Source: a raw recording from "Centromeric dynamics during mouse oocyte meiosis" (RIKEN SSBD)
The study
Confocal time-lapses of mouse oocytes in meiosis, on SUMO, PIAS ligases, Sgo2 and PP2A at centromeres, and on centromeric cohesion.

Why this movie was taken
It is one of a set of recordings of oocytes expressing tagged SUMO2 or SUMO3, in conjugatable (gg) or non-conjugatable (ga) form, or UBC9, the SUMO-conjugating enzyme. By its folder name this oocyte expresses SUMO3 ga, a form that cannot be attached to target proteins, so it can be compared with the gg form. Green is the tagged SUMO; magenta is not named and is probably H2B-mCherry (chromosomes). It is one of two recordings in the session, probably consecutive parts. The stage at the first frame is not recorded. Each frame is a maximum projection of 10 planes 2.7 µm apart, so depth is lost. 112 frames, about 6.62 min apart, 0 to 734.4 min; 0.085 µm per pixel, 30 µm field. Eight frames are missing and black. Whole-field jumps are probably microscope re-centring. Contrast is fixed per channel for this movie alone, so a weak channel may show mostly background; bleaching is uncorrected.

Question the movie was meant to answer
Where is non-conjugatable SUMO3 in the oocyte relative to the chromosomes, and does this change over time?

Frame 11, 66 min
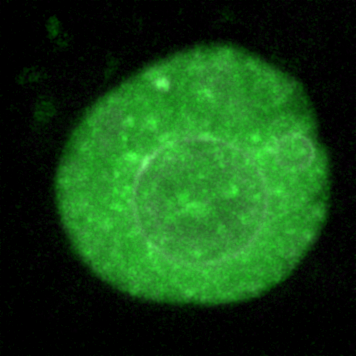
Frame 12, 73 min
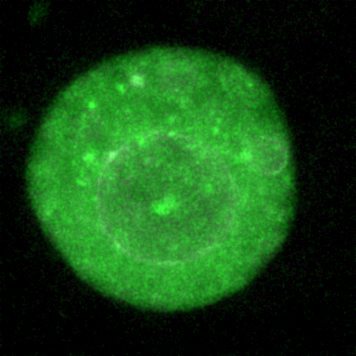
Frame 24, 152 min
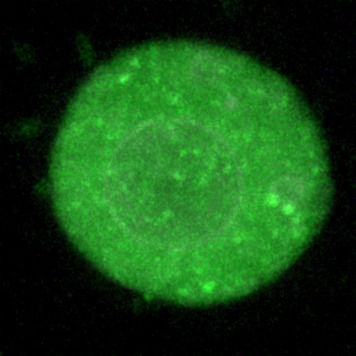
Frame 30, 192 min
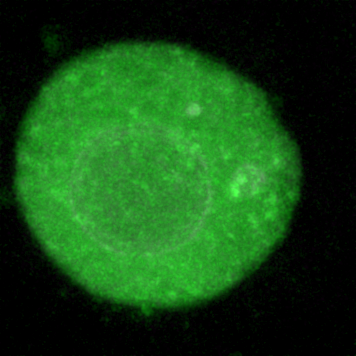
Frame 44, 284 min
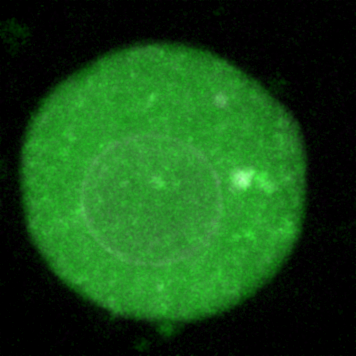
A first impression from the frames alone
A small nucleolus-like body takes in SUMO3 as it shrinks, then collapses into a compact chromatin clump during arrest. Seen: SUMO3 foci first sit beside the body's chromatin rim (126-152 min). By 205 min a SUMO3 patch lies within the hollow rim in projection. By 251 min the rim is replaced by a compact clump bright for SUMO3 and the probable histone, which then lasts for hours. The large nucleolus keeps its width, so this is not nucleus-wide condensation. Inference: the nucleolar core is lost and its heterochromatin shell closes in, with non-conjugatable SUMO3 gathering noncovalently at that site. The order, SUMO3 arriving before or during core loss, is unexplained. Projection could place a focus above the body and make it look internal.

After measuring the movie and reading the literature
Small nucleoli shrink; one leaves a chromatin clump
In one live mouse egg cell before division, two of two small nucleolus-like bodies shrank away over about four hours while the main one did not; one of the two ended as a dense chromatin clump that also holds SUMO3, but the other vanished with no SUMO3 gathering, so SUMO3 uptake is not needed for the shrinkage.

Tests the claim needs and could not have: z-planes, nucleolar and satellite markers, gg or tag-alone oocytes at this stage, and a second oocyte. One internal test came out against the strong claim: of two small bodies, only one gathers SUMO3, yet both shrink.

The egg cell is in prophase arrest until its nucleus breaks down at about 580-590 min. Its chromatin channel shows one large ring, about 11 µm across, and two small ones of about 3.2 µm, which look like chromatin shells round nucleolus-like bodies; that identity is inferred.

The reader's event is real. The flank body (A) narrows from 3.2 to 2.6 µm over three hours, then to 1.3 µm at 245 min, and is a solid clump by 258 min, stable for five hours. Four frames with no clean ring were left out. The large ring does not shrink while the nucleus widens. SUMO3 at A equals nucleoplasm until 139 min, first stands out at 159, is weaker at 172-179, and reaches 1.6-fold at 252 min. Green is stronger inside the ring than outside at 185, 205 and 218 min, but not at 179 and barely at 192-199, and inside equals rim later. Bleed-through is unlikely: the main rim has no green peak in six of six frames.

Body B shrinks over the same hours, from 3.1 to about 1.2 µm at 179 min, and is then lost from view. In 16 of 16 frames its SUMO3 is no higher than nucleoplasm (0.78-1.00) and no clump remains. It lies near the nuclear edge, so a faint remnant could be missed. A too was shrinking before its SUMO3 rose. SUMO3 is therefore not needed for core loss.

The simplest account: accessory bodies lose their core in late arrest, by an unknown route, and SUMO3 marks the compact heterochromatin that A, unlike B, carries. Another SUMO3 ga oocyte, L6, has two clumps bright in both channels just before breakdown, though green follows chromatin throughout that nucleus and one green spot lacks a chromatin clump. The nearest paper opened, PMC9194678, places SUMO2/3 at pericentromeric heterochromatin, in nucleolar dots and at the heterochromatin rim. What is left as new is the live sequence in one cell.

Could projection have made it? Not the collapse, which falls over 28 fitted frames and stays; but the inside position of SUMO3, yes, since planes are as far apart as the body is wide. It also prevents testing whether chromatin is conserved. The source paper was not found, and literature searches were few. A modest new case of known behaviour.

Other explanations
1. Core material moves from small bodies to the large nucleolus (coarsening). For: only the small ones shrink; the main radius rises about 1 px, very roughly 30-37 µm3 against about 19 µm3 in A and a similar amount in B. Against: no sustained rise later (67.0 then 66.3 px), the nucleus widens 17%, flattening would do the same, and R^3 is not the best law. About 20% as mechanism; compatible with the best explanation.
2. SUMO3 entering the body drives core loss. For: green over the body at 185-218 min, around the start of the fast phase. Against: 1 of 2 bodies shrinks with none, and A shrinks first. About 5% as a general cause; a local speeding-up at A is not excluded.
3. SUMO lies above, below or beside the body. For: maximum projection, planes 2.7 µm apart, mixed inside/outside values at 179-199 min, foci moving round the rim. Against: green enrichment stays with A from 159 min. Inside-the-core is undecided, about 50%.
4. Apparent shrinkage from plane position or an end-on view. For: unresolved frames gave falsely small rings. Against: the large-ring values fall steadily over 28 fitted frames, and the clump is stable for five hours. About 5%.
5. A neighbouring chromocentre merges with A instead of the shell closing. For: rim red rises and foci adjoin A at 146-179 min. Against: a closed even ring at 205-232 min. About 30%, overlapping the best explanation.
6. Bleed-through (under 10% as main cause: main rim has no green peak, foci are offset) or behaviour of the tag alone (not testable).

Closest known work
Nearest: PMC9194678 (opened, passages read): endogenous SUMO2/3 in mouse oocytes lies in the nucleoplasm with deposits at pericentromeric heterochromatin, as dots in the nucleolus in maturing oocytes, and strongly along the SN heterochromatin rim. Same: SUMO at compact heterochromatin and at nucleoli. Differs, and left as new: live tracking of accessory bodies shrinking in place, one of two ending as a SUMO3-bearing clump, with a presumed ga form.
PMC8082495 (opened, passages read): live fibrillarin-GFP and H2B-mCherry in GV oocytes; no shrinking accessory body in the passages read.
PMC10380668 and PMC11503394 (opened, key-word searches only): reviews of NSN-to-SN and the karyosphere; nothing returned on small bodies collapsing.
PMC10716162 (abstract only): oocyte major satellites coalesce into chromocentres and associate dynamically with the nucleolus; no SUMO or core loss in the abstract.
PMC6101414 (abstract only): small NPBs become one in zygotes by fusion; different stage and route.

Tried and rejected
Unsupervised tracking of ring A jumped to neighbouring spots and gave wrong radii in many frames; it was replaced by hand-seeded fits checked by overlay. Integrated red was rejected as a test of chromatin conservation, because a maximum projection does not preserve mass. The R^3 (Ostwald) law was tested and did not fit best. The four other part-1 movies were checked as controls but are past nuclear breakdown, with very faint green in the two viewed, so ga against gg could not be compared.

